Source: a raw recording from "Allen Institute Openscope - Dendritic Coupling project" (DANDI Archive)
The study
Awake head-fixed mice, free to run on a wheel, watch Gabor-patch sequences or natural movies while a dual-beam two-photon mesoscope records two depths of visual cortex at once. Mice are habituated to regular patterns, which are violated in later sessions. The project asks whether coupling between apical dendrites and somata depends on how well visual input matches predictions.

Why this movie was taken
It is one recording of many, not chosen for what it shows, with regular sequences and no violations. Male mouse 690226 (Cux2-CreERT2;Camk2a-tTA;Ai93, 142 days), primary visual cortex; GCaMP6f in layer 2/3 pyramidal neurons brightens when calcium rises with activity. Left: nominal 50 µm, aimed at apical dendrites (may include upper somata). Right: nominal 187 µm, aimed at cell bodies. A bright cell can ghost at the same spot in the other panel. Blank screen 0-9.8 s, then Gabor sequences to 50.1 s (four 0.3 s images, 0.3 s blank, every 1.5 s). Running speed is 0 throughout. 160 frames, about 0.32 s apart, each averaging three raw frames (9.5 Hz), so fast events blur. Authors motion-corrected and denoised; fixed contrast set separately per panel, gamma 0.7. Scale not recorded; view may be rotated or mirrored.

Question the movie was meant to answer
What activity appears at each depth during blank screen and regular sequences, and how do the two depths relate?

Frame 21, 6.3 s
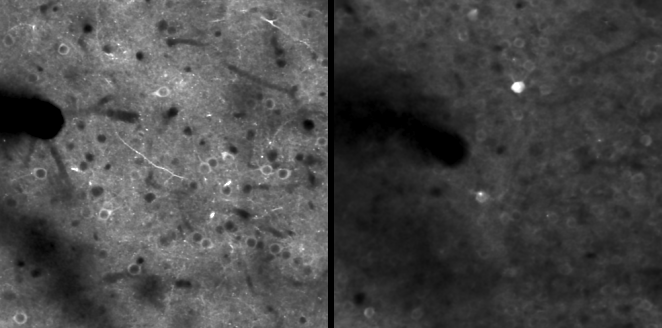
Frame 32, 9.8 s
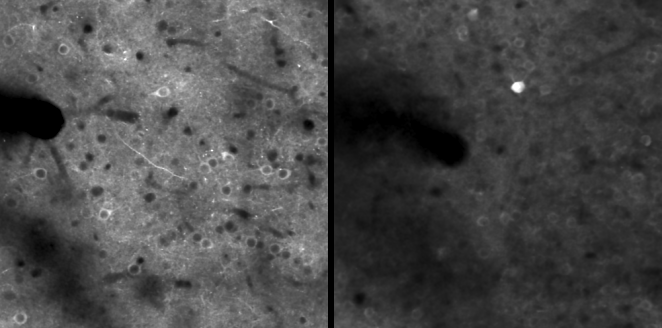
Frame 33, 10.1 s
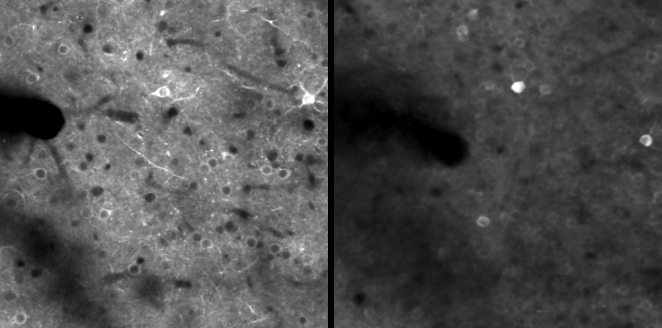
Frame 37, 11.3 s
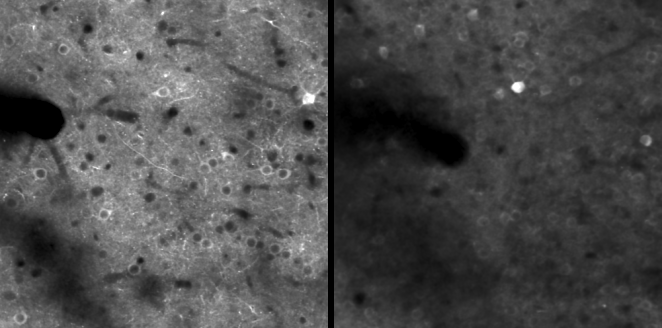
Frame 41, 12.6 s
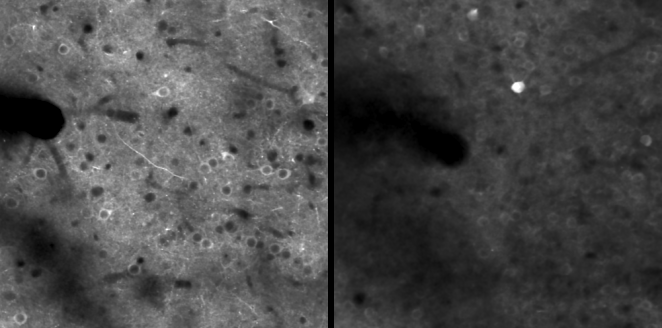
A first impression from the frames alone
Curved process follows the main dendrite strongly early and barely at all late. At 1.3 s the curved process is as striking as the main dendrite. At 6.9 s it is much weaker although the main dendrite is still very bright. At 14.2, 19.9 and 35.6 s it is faint, and at 47.6 s it hardly changes while the main dendrite is again very bright. A fixed spike-driven calcium signal, simply scaled, should dim both together. The changing ratio suggests that invasion of this branch is variable or declining (branch-level inhibition, channel state), or that the process belongs to another neuron. Display saturation of the main dendrite hides its true amplitude, so nonlinear scaling remains possible. Branch-selective coupling is close to the study's central question, but within the tuft rather than between tuft and soma.

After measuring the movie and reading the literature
One dendrite branch lights up by variable amounts
In one mouse, a curved dendrite brightened at all 13 events of what appears to be its parent cell's upper tree, but by an amount that varied about fourfold relative to the main dendrite; a steady fading over the movie is not established.

Two tests that the claim needs could not be run: tracing the branches in a z-stack and repeating the measurement on undenoised frames. One test came out against it: in the same tuft 17 days earlier the curved process keeps a nearly constant ratio to the trunk over 5 events, 1.02-1.38.

What is seen. A layer 2/3 tuft flashes repeatedly at the shallow depth. The curved process has a peak at 13 of 13 main-dendrite peaks. Over the 12 uncontaminated events its amplitude relative to unsaturated main pixels runs 1.22, 0.88, 0.75, 0.66, 0.50, 0.36, 0.58, 0.68, 1.14, 0.70, 0.38, 0.31. Quiet noise is about 20 units against peaks of 146-1662, and two halves of the process agree on which events are weak (r = 0.98). Drift, focus, repeated frames and ROI choice do not explain it.

The story of decline is not established. The ratio recovers at 40.7 and 43.5 s. The trend is p = 0.07 against main, 0.22 without the first event, and between 0.009 and 0.75 depending on which branch is the reference.

One fixed curve is also a poor account. A main event of 403 units came with 460 in the curved process, one of 936 with 352, and this ordering holds against all eight other references. Simulated common signals with branch-specific kinetics, three-frame averaging and noise reached the observed scatter in at most 1.5% of 400 runs. That does not model the authors' denoiser, and the excerpt is 50 s of a recording over an hour long, so the apparent trend could come from where the clip begins and ends.

A different neuron is unlikely given 13 of 13 and 5 of 5 coincident peaks. The process is not unique: br12 varies more, br11 nearly as much, while br10 and spot6 follow the main dendrite closely. A shared event size still explains 87% of log-amplitude variance. One tuft in another mouse shows changing ratios over three events.

The best account, for this one tuft, is tuft-wide events with graded, variable recruitment of some branches. The cause is untested: spike number or pattern, attenuation at branch points, local input and inhibition cannot be separated. A dependence on recent activity is post hoc and weakly supported.

In kind this is known. Nearest opened is PMC6974354, global layer 5 tuft events with rare branch-specific exceptions; PMC8979587 shows branch-specific calcium in layer 2/3 slices. What remains is one graded in vivo example. The record does not mention it.

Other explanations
1. One fixed monotonic transform of a common signal, with kinetics and averaging (0.13). For: steepness above 1 is possible (1.28 +/- 0.31; 1.18 +/- 0.32 with own peaks, so not distinguishable from 1). Against: inversions; simulation, at most 1.5% of runs.

2. Progressive decline over the movie (0.12). For: first event highest, last lowest; nominally significant against br14 (p 0.009) and main_all (p 0.036). Against: recovery at 40.7 and 43.5 s; not significant against the other six references or the main unsaturated pixels; not in the earlier session.

3. Blank screen versus Gabor. Curved 0.95 (3 events) vs 0.59 (9), p 0.036; br11 and br12 p 0.009, horiz 0.036; br10, spot6, spot7, br14 unchanged. Post hoc and fully confounded with time. Earlier session: the one blank-screen event (1.07) is not above the Gabor events (1.02-1.38).

4. Separate neuron (0.05). Against: co-activity 13 of 13 and 5 of 5. Not excluded anatomically.

5. Overlapping neurites or author denoising (0.25 as a contributor, 0.1 as the whole cause). For: frames 83-94 show neighbouring neurites at the lower end, one curved-ROI peak without main, and even parts of the main dendrite do not keep one ratio. Against: split halves agree; br10 and spot6 stay tight.

6. Saturation, drift or focus: rejected as main cause.

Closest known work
Nearest opened: PMC6974354 (passages), awake V1 layer 5 tufts, GCaMP6s. Same: tuft-wide events, sibling correlation 0.92 (here 0.91 for curved); branch-specific events under 3%, mostly smallest, unaffected by vision or locomotion. Differs: layer 5; presence or absence rather than graded ratios.

PMC8979587 (opened, passages): in layer 2/3 slices, backpropagating spikes evoke very different calcium in sister branches, depending on branch structure. Same cell class and branch specificity. Differs: slice; stable branch differences rather than event-to-event change.

PMC13050696 (opened, passages): review of variable backpropagation with branch failures and activity-dependent attenuation. Differs: mainly layer 5 and CA1.

PMC6740370 (Waters 2003, title only from a reference list; unavailable): supralinear calcium influx into layer 2/3 tufts in vitro and in vivo. Not read.

PMC12929537 (abstract only): human layer 2/3 non-linear calcium profile along the apical dendrite.

Left as new: only a graded, event-by-event example in one awake layer 2/3 tuft.

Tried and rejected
Fixed scaling or single power law; common signal with kinetics, averaging and smoothing, by simulation; saturation, by never-saturated pixels; pixel noise, by split halves; drift, focus proxy, duplicated frames and ROI choice; three-frame integrals, own peaks and trough-to-peak amplitudes give similar ratios. The pre-event-referenced values of a check are discarded for closely spaced events because their baseline overlapped the preceding event; a check replaces them. Sub-tree clustering of residuals did not survive a common-mode reference. Frame 85 excluded as contaminated. Not run because unavailable: z-stack tracing, undenoised frames, full 37,457-frame recording.

